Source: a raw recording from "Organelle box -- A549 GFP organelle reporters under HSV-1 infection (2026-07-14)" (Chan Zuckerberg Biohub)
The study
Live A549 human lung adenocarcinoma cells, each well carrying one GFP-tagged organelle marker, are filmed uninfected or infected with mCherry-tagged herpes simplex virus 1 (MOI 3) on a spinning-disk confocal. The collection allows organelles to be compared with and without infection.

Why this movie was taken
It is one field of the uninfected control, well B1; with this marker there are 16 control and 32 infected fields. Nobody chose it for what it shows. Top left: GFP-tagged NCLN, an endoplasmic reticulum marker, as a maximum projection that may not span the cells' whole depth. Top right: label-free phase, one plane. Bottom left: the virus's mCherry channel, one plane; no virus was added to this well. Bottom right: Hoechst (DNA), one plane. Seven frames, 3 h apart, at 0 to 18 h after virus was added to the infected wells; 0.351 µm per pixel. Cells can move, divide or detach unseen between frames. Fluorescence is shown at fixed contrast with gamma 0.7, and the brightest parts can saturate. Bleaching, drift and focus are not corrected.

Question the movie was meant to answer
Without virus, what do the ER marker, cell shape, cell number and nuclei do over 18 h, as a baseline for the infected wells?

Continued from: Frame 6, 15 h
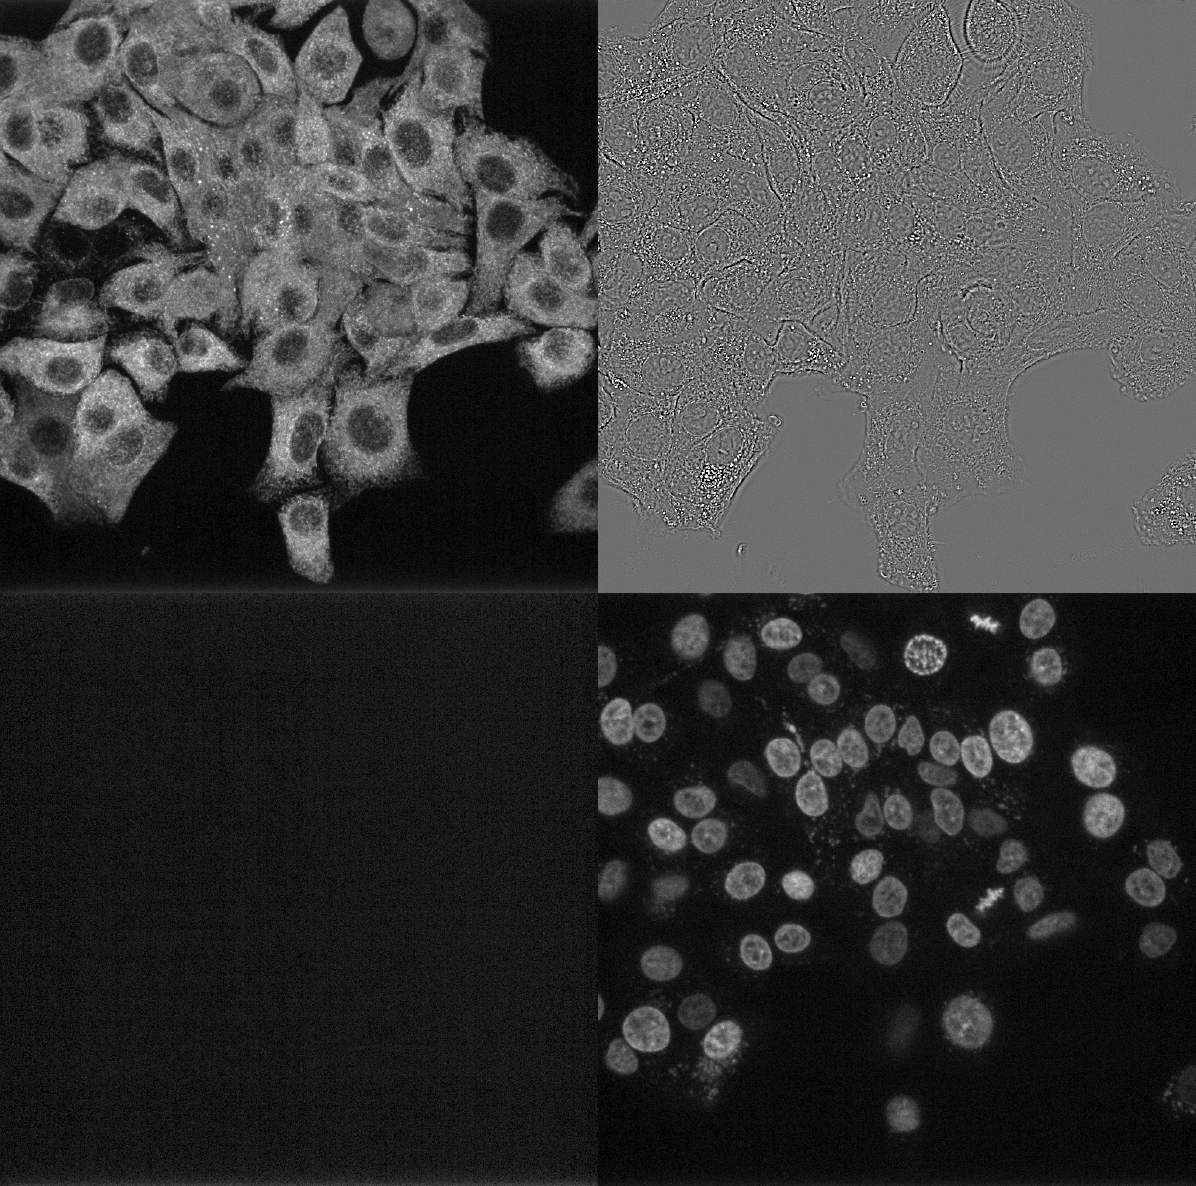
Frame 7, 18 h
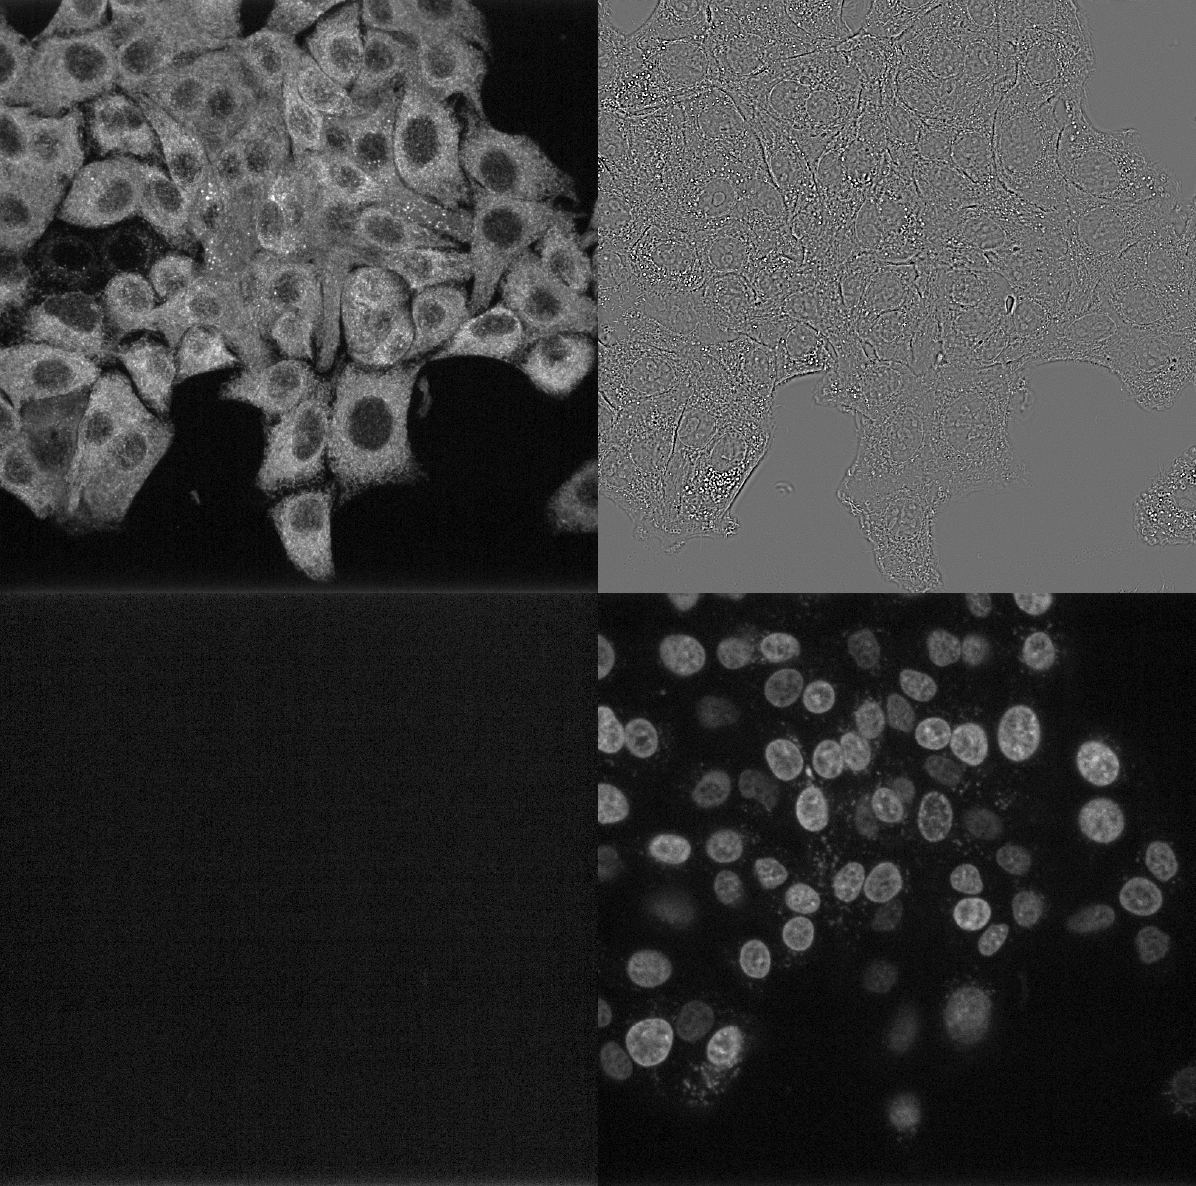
The sheet has probably completed all three divisions caught at 15 h. Near the top, the prophase nucleus and metaphase plate have given way to four interphase nuclei, although their pairing is uncertain. At the lower margin, the third plate and a neighbouring nucleus have been replaced by three interphase nuclei. NCLN there fills a compact cluster with a smooth outer outline, so the boundaries between daughters remain unclear.

Two more cells probably divided entirely between frames. Left of centre, one nucleus has become two smaller ones in small, round, NCLN-bright cells that have yet to re-spread. Just above the former isolated pair, one nucleus has been replaced by two small, dim ones, with a new cleft in the NCLN signal between their cells. The small bright nucleus noted at 15 h has dimmed and become textured, fitting early G1. No mitotic figure is clear now.

In the formerly vacuolated area two smooth nuclei lie in flatter, NCLN-filled cytoplasm. The dim patch still holds its two nuclei and has not brightened.

Visible nuclei have risen from about 57 to about 70 over 18 h, an increase that the inferred divisions can nearly account for. NCLN-positive cytoplasm has spread from about 56% to 73% of the field. NCLN remains cytoplasmic around dark nuclei and mCherry stays empty: a proliferating, migrating baseline without sheet-wide rounding or ER collapse.

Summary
A549 cells divide and crawl in this well, turning a loose island into a more continuous sheet. The ER enters each daughter with the cytoplasm. At 0 h about 57 visible nuclei lie in an island, a separate pair and outliers. One division had probably finished by 3 h and another by 6 h. Two mitotic cells at 9 h became daughters by 12 h, when a third, central cell had probably also divided. One of the isolated pair, in mitosis at 12 h, had divided by 15 h, and two large-nucleus cells probably divided unseen in the same interval. Three more cells at 15 h (two metaphase plates, one of them in the domed lower-margin group, and one prophase) had probably divided by 18 h, and two others fell between frames. NCLN is excluded from chromosomes in mitosis and surrounds daughter nuclei afterwards, as expected for ER re-forming the envelope. Migration joined the pair and right-hand group to the island by 15 h.

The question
The movie answers the question partly. Without virus, NCLN stays cytoplasmic around dark nuclei, with no sheet-wide collapse (0–18 h). Typical NCLN brightness within cells falls by nearly 30%, mostly by 9 h, while NCLN-positive area grows from about 56% to 73% of the field and summed signal ends within about 10% of its start. Spreading and thinning probably explain much of the fall, though bleaching is uncorrected; two other control fields dim by a similar 26–30%. Modest dimming alone is therefore not a viral effect. Cells round individually, mostly in mitosis, and re-spread unevenly (9–18 h). Visible nuclei rise from about 57 to about 70; about 13 probable divisions, most after 9 h, nearly account for this. Interphase nuclei remain smooth ovals, and mCherry stays nearly empty apart from a faint patch at 0–3 h. In one infected field viewed for comparison, mCherry appears from 6 h, cell coverage shrinks and Hoechst becomes rim-like, none of which this control shows. Infected wells should therefore be judged against individual, reversible rounding and a spreading sheet. One field gives no variance. Three-hour gaps hide events, projection mixes thickness with ER amount, and single-plane Hoechst misses some nuclei.

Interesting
1. Cell-in-cell structures may form and resolve. The NCLN-poor spaces (0–6 h) give way to an NCLN-filled sphere (9 h) with two nuclei inside or overlapping it; at 15 h a round NCLN outline encloses one nucleus and borders the other, and by 18 h both lie in flatter cytoplasm. The domed lower-margin cell ends as a smooth cluster with about three nuclei, after a metaphase there. In other work mitotic rounding can drive entosis (PMC5505699) and an engulfed cell can survive and leave (PMC7563411), but overlap and binucleation remain possible; confidence is low to moderate. Test with membrane and LAMP1 labels, z-stacks and 10-minute imaging.

2. Low NCLN may be inherited. The dim patch holds two close nuclei from 0 to 18 h, with about a sixth of the usual NCLN around them, and never brightens, suggesting sisters with silenced or lost reporter. The dimness is clear; the kinship is a guess. Test by lineage tracking, sorting and transgene sequencing.

3. The lower-left edge cell and the lower-right outlier keep Hoechst-positive specks beside the nucleus, near phase-dense granules. These may be lysosomes or lamellar bodies trapping dye, or engulfed DNA; confidence is moderate that they persist, low on identity. Test with LysoTracker, ABCA3 and DNase-treated fixed cells.

